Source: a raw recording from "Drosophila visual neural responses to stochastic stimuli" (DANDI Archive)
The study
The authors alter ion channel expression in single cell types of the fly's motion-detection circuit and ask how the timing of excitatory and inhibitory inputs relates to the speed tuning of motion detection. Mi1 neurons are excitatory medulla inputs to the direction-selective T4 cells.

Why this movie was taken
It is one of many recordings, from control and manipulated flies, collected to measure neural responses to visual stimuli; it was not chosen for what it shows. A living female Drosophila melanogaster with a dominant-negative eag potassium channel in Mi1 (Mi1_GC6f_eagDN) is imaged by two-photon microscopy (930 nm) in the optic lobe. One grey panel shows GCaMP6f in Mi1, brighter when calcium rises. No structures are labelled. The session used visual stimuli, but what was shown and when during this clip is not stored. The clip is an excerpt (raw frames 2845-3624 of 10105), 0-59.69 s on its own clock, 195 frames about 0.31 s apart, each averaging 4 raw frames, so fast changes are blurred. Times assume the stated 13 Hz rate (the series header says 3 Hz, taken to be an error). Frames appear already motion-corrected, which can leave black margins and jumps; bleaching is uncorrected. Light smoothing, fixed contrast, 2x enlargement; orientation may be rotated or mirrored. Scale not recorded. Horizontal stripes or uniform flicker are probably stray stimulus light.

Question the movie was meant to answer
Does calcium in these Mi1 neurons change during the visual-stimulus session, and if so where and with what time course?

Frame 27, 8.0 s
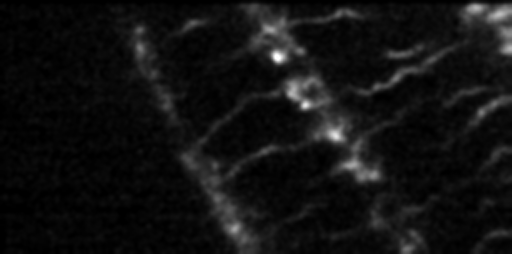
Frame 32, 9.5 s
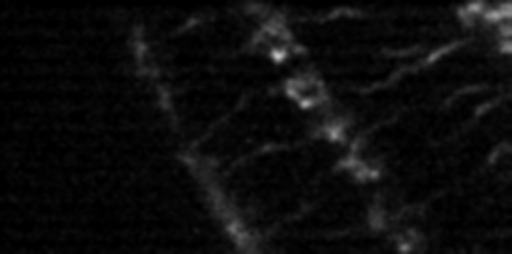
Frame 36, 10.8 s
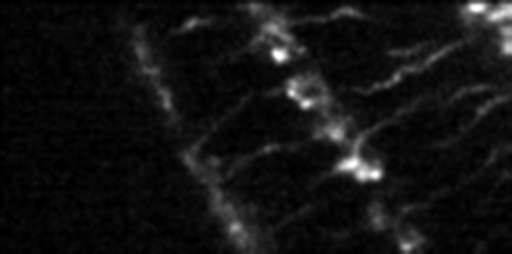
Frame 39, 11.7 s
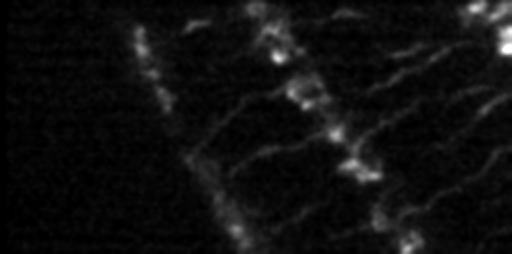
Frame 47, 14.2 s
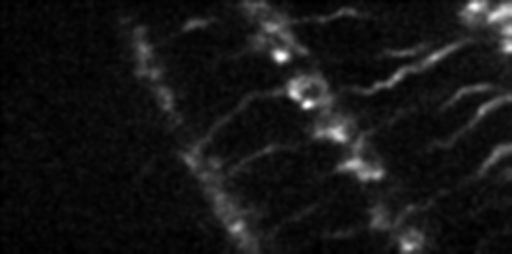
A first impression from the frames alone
The forked cell tends to peak at a similar delay after each switch to steady light, so its calcium may be stimulus-locked rather than spontaneous. Frames and notes: after steady light begins at 8.0, 17.8, 37.8 and 48.0 s, the forked arbor is at or near a peak at 10.8-11.1, 20.3, 40.0-40.3 and 50.2 s, about 2.2-2.8 s into each epoch. It climbs again in the last, truncated epoch. The notes treat these as separate local events, and an average over whole epochs (no reliable difference between states) would hide a brief event at a fixed delay. Inference: the striped state may contain structured light that reaches this column at a set time, such as a moving edge, or the cell may rebound slowly after flicker. Spontaneous activity need not keep this delay. Limits: the epoch from 28.0 s shows only a gradual climb to about 32.6 s, a second rise occurs at 42.5 s, the arbor also rises in flicker near 37.2 s, and the peak times were read after the fact.

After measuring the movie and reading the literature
Delayed peaks in one fly neuron: not established
One fly visual neuron brightens most at 2.3 to 2.9 seconds into three of five complete periods of steady light, but it brightens in as many cycles at two other times, and this short clip cannot tell a true delay from chance.

The claim needs the stimulus log and many cycles. Neither is here, and the tests available are weak: an injected 0.5 dF/F event in every epoch is detected in only 16% of runs. I therefore call the interpretation undecided, not refuted.

What is seen: one Mi1 cell whose arbor, stalk and neurite rise together (r=0.85-0.88). Its rises at 10.8-11.1, 20.3 and 50.2 s keep the arbor's shape and do not follow in-plane shift, so they are calcium-like events. Light alternates with a 10.0 s period. Stray light in flicker leads the calcium signal by one frame (r=0.43-0.52), as expected of an ON cell.

What is narrowed: the fork peaks at 2.3-2.9 s in 3 of 5 complete steady epochs, not after each switch. In the other two the maximum falls at 4.3 and 4.7 s. The cell has events in four cycles near 2.3 s, but also in four near 4.1 s and four at the end of flicker; random phases match that count about 43% of the time. Delay spread over the five epochs is at chance (p=0.47).

What speaks for the claim: fork shape repeats in steady light (p=0.003 raw, 0.023 residual), and a late-window test on the residual gives p=0.016, fairly stable to the assumed switch time. None survives correction for twelve regions, and the same cell's stalk and neurite do not agree. Other structures in this field lean to the same delay: 25 of 32 automatic ROIs have their best window at 2.1-3.2 s, jointly p=0.077, and the population is higher there in four of five epochs, the fifth being zero. If anything is locked, it may be the field and not the forked cell alone.

The lean is not repeated in 0 of 5 other movies, meaning none shows it. The same fly's second recording has only a slow recovery peaking later, near 3.4 s, and the cell could not be matched there. Background light has no step at 2.3 s, but patterned light of unchanged total would be invisible.

Averaging and registration are unlikely to produce the pattern; the short excerpt could, by chance alignment. Cause (stimulus, rebound, arousal, z-motion, eag manipulation) is untested.

The source paper could not be opened. The nearest opened paper, PMC13211874, reports averaged Mi1 flash responses and not this. I label the finding 'not real' in the sense that a regular delay is not established; the events themselves are real.

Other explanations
1. A stimulus event at a fixed time in steady light (about 12%). For: this movie's population shares a small bump at 2.2-3.1 s (hand ROIs p=0.02, automatic ROIs p=0.20, joint p=0.077). Against: mean background shows no step there (4.1-4.6 throughout); five other movies with the same kind of cycle do not repeat it. Structured light of unchanged total cannot be excluded.
2. Slow rebound after flicker (about 10%). For: this population is low for about 0.3-2 s after flicker stops; the same fly's second recording also dips and recovers, but slowly and later, to about 3.4 s, where 4 of 36 ROIs are significant at 3.1 s. Joint steady-epoch timing is non-random there (p=0.009) and in the slowpoke fly (p=0.0085), the latter at the 1.5 s edge where flicker responses decay. Against: 2 of 5 fork epochs have their maximum at 4.3-4.7 s.
3. Shared fluctuation from arousal, movement or slight z-motion as the main cause (about 11%). For: fork correlates 0.29-0.54 with other structures (left stratum 0.49, C_spot 0.46). Against: the 10.8 and 50.2 s peaks survive population removal; no in-plane shift link. Z-motion is untested.
4. Stray light or saturation (about 2%). Row background was subtracted and the events stay in one arbor and neurite.

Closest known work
Nearest opened: PMC13211874 (passages). Same: Mi1, GCaMP6f, two-photon, full-field flashes and ternary noise; Mi1 shows a transient at light onset, a plateau, and return to baseline at offset. Different: averaged evoked responses; no delayed single-cell events in steady light in the passages read. What would be left as new is only a cell-specific event 2.3-2.9 s into steady light, and that is not established.
PMC8891015 (passages): Mi1 voltage correlates positively with luminance under white noise. Compatible with the one-frame-lag correlation to background light here (0.43-0.52). Different: electrophysiology.
PMC5435463 (passages): Mi1 to T4 anatomy only.
PMC3012687 (not opened; abstract opening): intrinsic activity in the fly brain gating visual information.

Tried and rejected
Circularly shifting all switch times together, as the reader proposed, is uninformative for a periodic stimulus (it only moves the delay), so epochs or blocks were shifted independently. The reader's four chosen epochs give p=0.015, but the selection is post hoc and treats 40.3 s as a maximum; allowing the best four of five gives 0.06. Automatic ROIs in six movies: 0-22% pass p<0.05 raw, many at the 1.5 s edge where flicker responses decay. Other regions pass some periodicity tests after population removal (E_ring 0.0105, left stratum 0.009, neurB 0.009), which fits state differences as well as a fixed delay. A check returned nothing and was replaced by; the end of a check failed and was redone in a check.

Processing: averaging four raw frames limits delays to about 0.31 s and cannot create a 10 s lock. The excerpt is the main limit: five complete cycles, so chance alignment is easy. A single optical plane leaves z-motion open. The 13 Hz rate is assumed; a wrong rate rescales all delays but not the cycle fractions.

